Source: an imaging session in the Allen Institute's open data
# A mouse that answers with its legs, and the few cortical cells that report its pictures

This mouse was trained to lick when a picture changed, but its first answer was to stop running. Its speed had halved about 230 ms after a change, some 300 ms before its tongue reached the spout. Half of its recorded misses were changes that it noticed and licked for a moment too late.

That early stop sets a deadline for the visual cortex. In the patch of primary visual cortex (V1) imaged here, a change signal appeared within 100 ms, in time to matter. Yet very few cell bodies were visibly involved. Four of 159 excitatory neurons produced half of all detected activity during the task, and the strongest of them peaked after the picture had gone and the mouse had braked.

## The circuit and the experiment

Excitatory neurons in layer 2/3 of V1 combine input from layer 4, from their neighbours and from other cortical areas, and send the result to higher visual areas. Local inhibition keeps their firing sparse. Here they carried the calcium indicator GCaMP6f and were imaged 31 times a second, 175 µm below the surface, in one head-fixed adult female mouse.

Responses below are percentage rises in fluorescence. An "event" is a detected calcium rise, probably a burst: under such conditions often fewer than 10% of single spikes are detected (Huang et al., 2021, eLife). The neuropil, the mesh of excitatory axons and dendrites between the cell bodies, gives a second signal that pools many neurons.

For an hour, one of eight natural pictures flashed for 250 ms every 750 ms, repeating until another replaced it. A lick 150 to 750 ms after the change earned water, and a premature lick postponed the change. On 182 occasions a flash was left out. The mouse knew the pictures from 26 earlier sessions but had met omissions in only one. It ran on a disc for three quarters of the task. Five minutes of grey screen came before and after, and the session ended with ten showings of a 30-second film.

## 1. The stop comes first, and half the misses are late licks

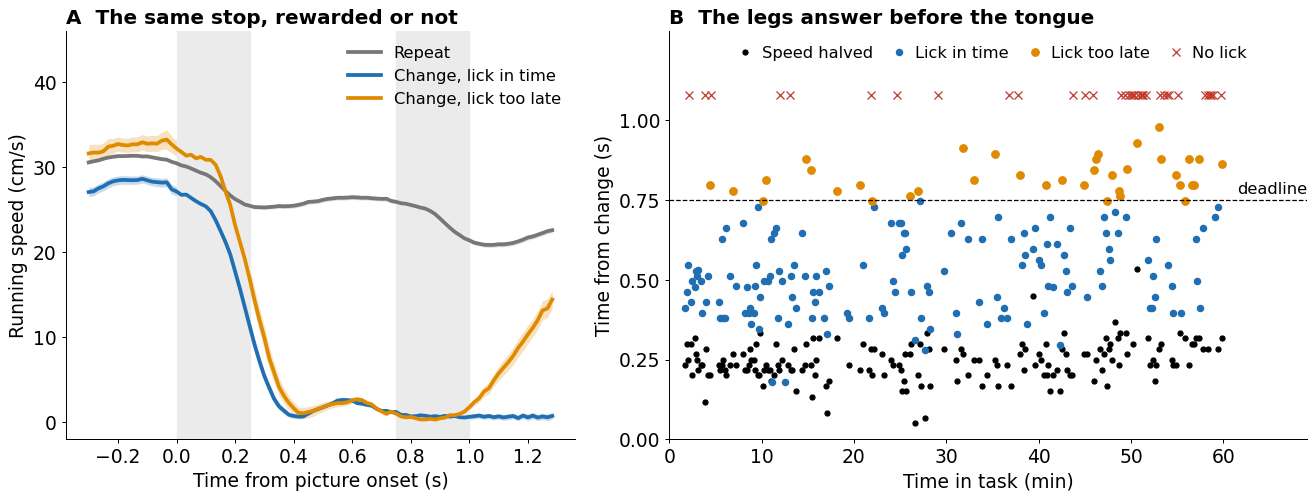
The mouse was running at 180 of the 217 scored changes, typically at 30 cm/s. It stopped, dropping below a quarter of its speed, after 94% of them, compared with 18% of repeated flashes. Braking for a change was evident by about 150 ms. The mouse also licked at 13% of repeats, nearly always stopping as well, so the stop is probably the opening move of the licking response.

Only 67% of changes counted as hits. But in 37 of the 72 misses the mouse licked between 0.75 and 0.98 s, just past the deadline, and it had stopped on all 36 of those trials on which it was running (panel A). It had been going faster than on hits, 34 against 30 cm/s. In the other 35 misses no answering lick came for at least two seconds. The mouse was already standing or slow for over half of these, and stopped for only about a third of the rest.

In the last quarter of an hour the hit rate fell from 80% to 38%, and the pupil grew by half in area. When running, the mouse still stopped for 89% of changes, down from 96%. Its median lick slipped from 510 to 700 ms, while braking slipped by only 50 ms (panel B). Late licks rose from 12% to 28% of changes, but changes with no lick rose further, from 7% to 35%.

About a third of the collapse was therefore slow licking, and the rest was a failure to answer. Fading thirst is a plausible cause, though it was not measured.

## 2. A handful of cells carries the familiar pictures

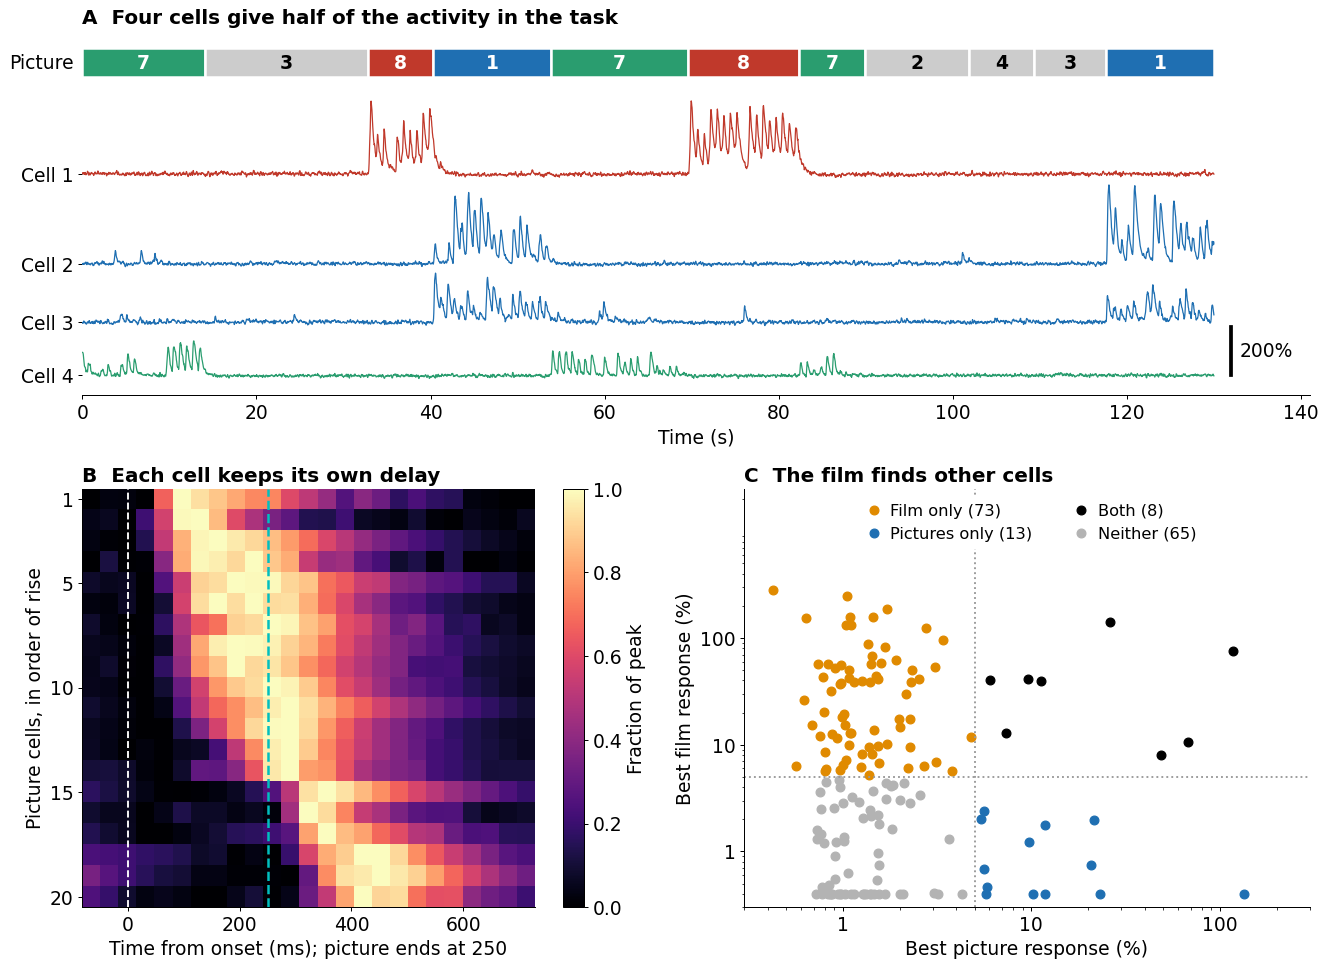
Only 21 cells (13%) showed a repeatable rise of at least 5% locked to the flashes. The count depends on the bar: it is 44 at 2% and 12 at 10%. One of the 21 fired in the grey gaps, leaving 20 that can be called picture cells. Sixteen of these answered a single picture, and a cell's second-best picture typically gave 13% of its best response. The median flash produced an event in just one or two cells.

Even among the picture cells the work was unequal. Two cells supplied 39% of the summed event amplitude of the whole field during the task, and four supplied 52% (panel A). The strongest fired on 94% of the flashes of its favourite picture, with a mean rise of about 130%. It produced no detected event in 15 minutes of grey screen and film.

These few cells were informative. On held-out single flashes, the 21 identified the picture about 75% of the time, as well as all 159 together. The remaining 138 managed 36%, against a chance level of 12.5%, perhaps partly through stray light from the neuropil, which alone reached 63%. Accuracy changed little between the early and late session.

Summed activity differed fivefold between pictures, yet the running mouse stopped for at least 86% of changes to each one. The animal presumably draws on far more cortex than this patch.

Such sparseness agrees with other work, in which about 1.5% of V1 cells in awake mice answered any one natural image (Yoshida and Ohki, 2020, Nature Communications). The likely mechanism is a high threshold: inhibition lets a cell burst only when the picture closely fits its inputs. The indicator's bias towards bursts exaggerates the inequality.

## 3. Many quiet cells are waiting for other sights

The film drove 81 cells (51%) by the same 5% standard, and 73 of them had not answered the flashes (panel C above). These film cells went from under one event a minute at the end of the task to about six during the film. About a dozen strong film responders had not made one large transient, a rise above 30%, in the whole task hour. Strong film responses were brief, typically 0.65 s in each 30-second showing.

A cell's response to the pictures said nothing about its response to the film (rank correlation −0.01). Eight cells answered both, close to the 11 expected by chance. Arousal is an unlikely explanation, since the pupil was already wide before the film began and each cell fired at its own moment in it.

It is tempting to conclude that long training had silenced the cortex for these pictures, and familiar pictures do evoke less activity than new ones in this task (Garrett et al., 2020, eLife). But a simpler account may suffice. Eight quarter-second pieces of the film, scattered through it, recruited roughly 15 to 25 cells, depending on how a rise is measured, against 21 for the eight pictures. The film probably reaches more cells mainly because it shows more things, though without new pictures an effect of familiarity cannot be excluded.

## 4. Some cells answer a picture's arrival, others its end

The picture cells did not rise together to their favourite pictures (panel B above). Twelve reached half their peak between about 55 and 150 ms, and two did so near 200 ms. Six, including the strongest cell in the field, got there at 290 to 350 ms, after the picture had vanished. The five cells that preferred one particular picture rose at about 60, 60, 125, 210 and 340 ms.

For a given picture these delays were stable, typically differing by 5 ms between separate halves of the trials, although absolute times are uncertain by about 30 ms. But the delay could depend on the picture. Two of the six late cells answered other pictures weakly within about 60 ms.

The late responses rose 40 to 100 ms after the picture ended, much as the fastest cells followed its start. They probably mark its disappearance, when a dark or bright region returns to grey. A cell that prefers brightening would then answer the start of one picture and the end of another. With only one flash duration, this remains an inference.

The main response of these six cells came after the mouse had halved its speed, too late to trigger the stop, though still ahead of most licks. Two also had an earlier component. When its picture was new, the strongest cell began to rise at about 100 ms and had reached over a third of its peak by 230 ms.

## 5. An early change signal tracks detection but does not explain false stops

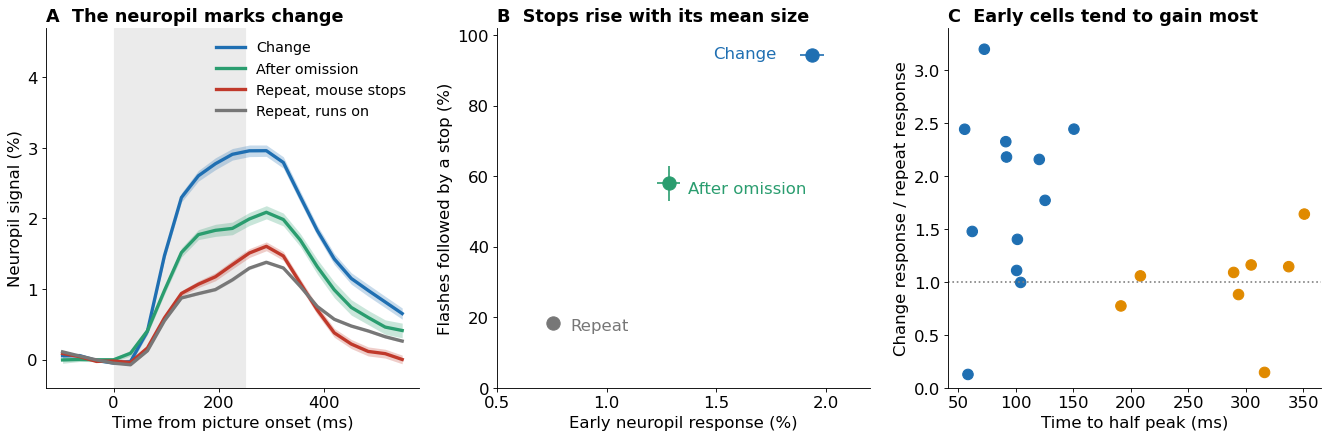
The neuropil distinguished a change from a repeat by 65 to 100 ms. In the running mouse, its response at 70 to 170 ms averaged 0.76% for repeats and 1.94% for changes (panel A). A randomly chosen change gave the larger response about nine times in ten. The difference survived allowance for picture, speed, pupil, eye movement and brain motion. It was not caused by braking, since stops at repeated pictures came with only 0.83%.

Among cell bodies, 15 of the 20 picture cells answered their picture more strongly when it was new. The twelve early cells typically doubled their response, while the eight later cells gained 7% (panel C, blue and orange). That split is only suggestive, because it was drawn after the fact and the continuous trend with delay was not significant. Only one or two further cells were reliably recruited by changes, although scattered firing in the rest of the field also rose.

Omissions provide a natural comparison. The flash after an omission shows the same picture as before and was never rewarded. Yet its early neuropil response was intermediate, 1.28%, and so was the behaviour: the mouse stopped on 58% of these flashes (panel B). It stopped for only 5% of the omissions themselves. The early cell bodies showed a smaller, statistically uncertain gain after omissions.

The probable mechanism is adaptation. Repetition weakens the pathways that a picture uses, a new picture finds rested ones, and a longer gap allows partial recovery. A model with depressing synapses reproduces this pattern of errors in other mice (Hu et al., 2021, PLoS Computational Biology).

The signal also separated the two kinds of miss. It was full-sized before late licks, 2.08% against 1.92% before hits, and it did not shrink in the running mouse as the hit rate collapsed. When no lick came, it was only 1.31%, and the early cells lost their change gain. The shortfall was clear only when the mouse was standing or slow, so a change of state may have weakened both signal and response.

One result goes against a simple threshold on this signal. Among repeats, or among flashes after an omission, its size did not predict a false stop once the animal's state was allowed for. On repeats, the early activity of all 159 cells ranked stop trials above other trials 52% of the time, and their activity before the flash did so 54% of the time, where 50% is chance. The mouse's own recent behaviour, especially its speed, reached 74%. My guess is that false stops arise mostly from a readiness to act that builds elsewhere.

## 6. Most cells that answer an omission also like a grey screen

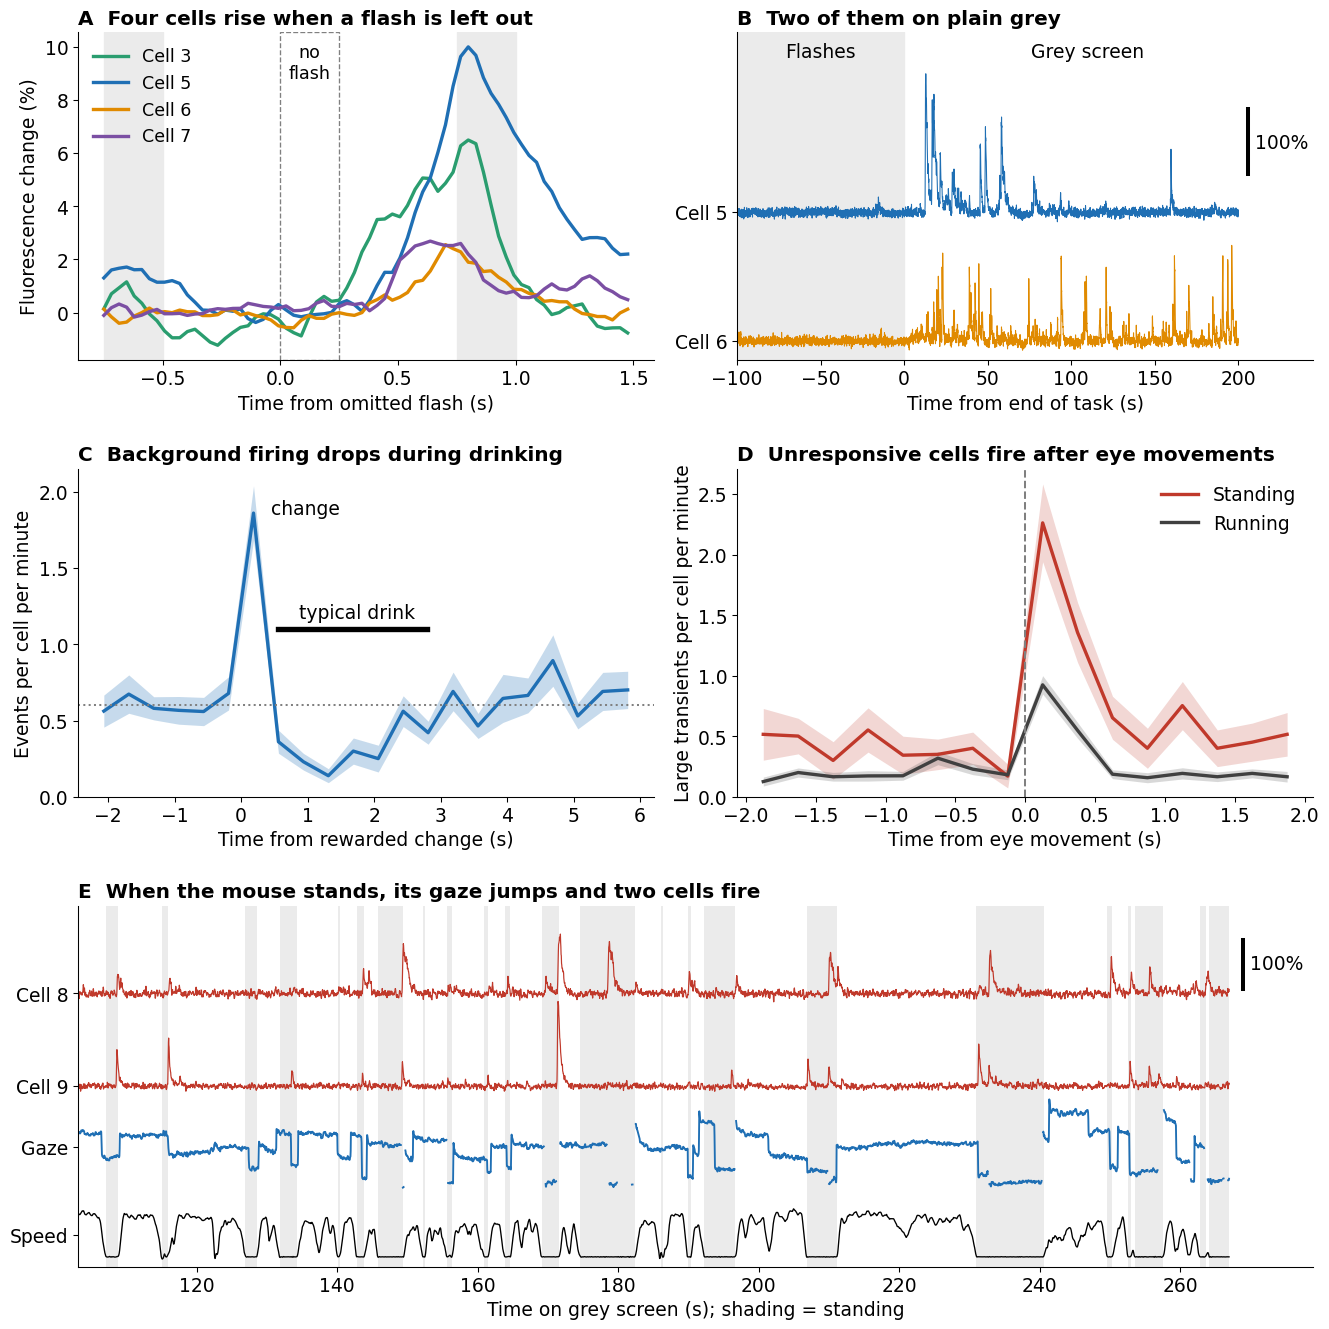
Picture cells did not fill in a missing picture. When their favourite was omitted, they typically gave under 3% of their usual response.

Four cells clearly did fire during omissions (panel A). Three fired on 21%, 18% and 8% of them, compared with about 1% of ordinary flashes. One was also a strong picture cell, and it fired in omissions of the other seven pictures. Their first events typically came 500 to 650 ms after the flash was due, far later than a visual response.

These three were among the four most active of all 159 cells on the long grey screens, when no flash was due (panel B shows two). The other was the cell that fired in the ordinary gaps. It produced 25 events a minute between pictures and about one a minute during them.

The economical reading is that each flash inhibits these cells and that they recover at different speeds. One escapes within the usual half-second gap, while the others need the longer gap of an omission. They need not be signalling a violated prediction. Expectation is not excluded, however. Two fired faster during omissions than their average on grey, and the fourth omission cell, nearly silent on grey, fired on 6% of omissions against 0.2% of flashes. VIP interneurons, which can release excitatory cells from inhibition, are known to ramp up during omissions (Garrett et al., 2020) and could supply that push. They were not recorded here.

## 7. The circuit goes quiet during drinking

After a rewarded change the mouse licked for about 2.3 s. Background activity in the 138 cells not locked to the flashes fell from about 0.6 to 0.24 events per cell per minute, then recovered as drinking ended (panel C). While the mouse stood and licked, picture cells gave half to two thirds of their running response. The picture could then be identified on 56% of flashes, down from 79%.

Loss of running is the obvious explanation, and running did raise film responses by about 40%. But it does not seem to explain the background dip. Stops without a lick produced none, whereas stops with an unrewarded lick produced a brief one. The pupil narrowed during drinking, so a brief fall in arousal that lowers cortical gain is a reasonable guess.

The poorer picture code cannot be pinned on drinking. When the mouse stood without licking, identification was just as low, 57%. The typical picture cell kept most of its response, but the two strongest fell to about a quarter. Such standing filled only two minutes of the task, mostly late, with a wide pupil and a shifted gaze.

## 8. Some cells that answer neither pictures nor film fire when the eyes move

Sixty-five cells (41%) met the standard for neither flashes nor film. They were alive, making a median of seven large transients in 75 minutes. Forty-one made at least one during the film, so some may be visual cells that respond too rarely to qualify.

As a group, they made large transients three to four times as often when the mouse stood without licking as when it ran, both in the task and on the final grey screen. Much of this followed the eyes. The standing mouse made rapid eye movements over twice as often, and held its gaze to one side two thirds of the time. Even during running, transients were about seven times as frequent in the half second after an eye movement as at other times (panel D). With the eye still and in its usual position, the advantage of standing shrank to twofold or less.

A few cells dominated the effect. On the grey screen, two of them fired almost only around standstills, and 31 of their 40 transients came within half a second after an eye movement, periods that filled 13% of the time (panel E). The transients rose sharply and decayed like ordinary calcium signals, which argues against a mere shift of focus. In other mice, V1 receives a non-visual eye-movement signal from the pulvinar nucleus of the thalamus, even on a grey screen (Miura and Scanziani, 2022, Nature). That input could drive these cells, as could the shifting retinal image or accompanying body movements.

## What this patch of cortex does

In this one mouse, upper V1 offered two kinds of information. A few highly selective cells reported which picture was present, some as it arrived and some after it ended. The size of the early response, in those cells and in the neuropil, reported how fresh the picture was, and its average matched how often the mouse stopped. Whether that signal causes the stop would take an intervention to show. What the session does show is that, as long as the mouse ran, the cortex went on marking changes and the legs went on answering them, even when the lick came too late to count.

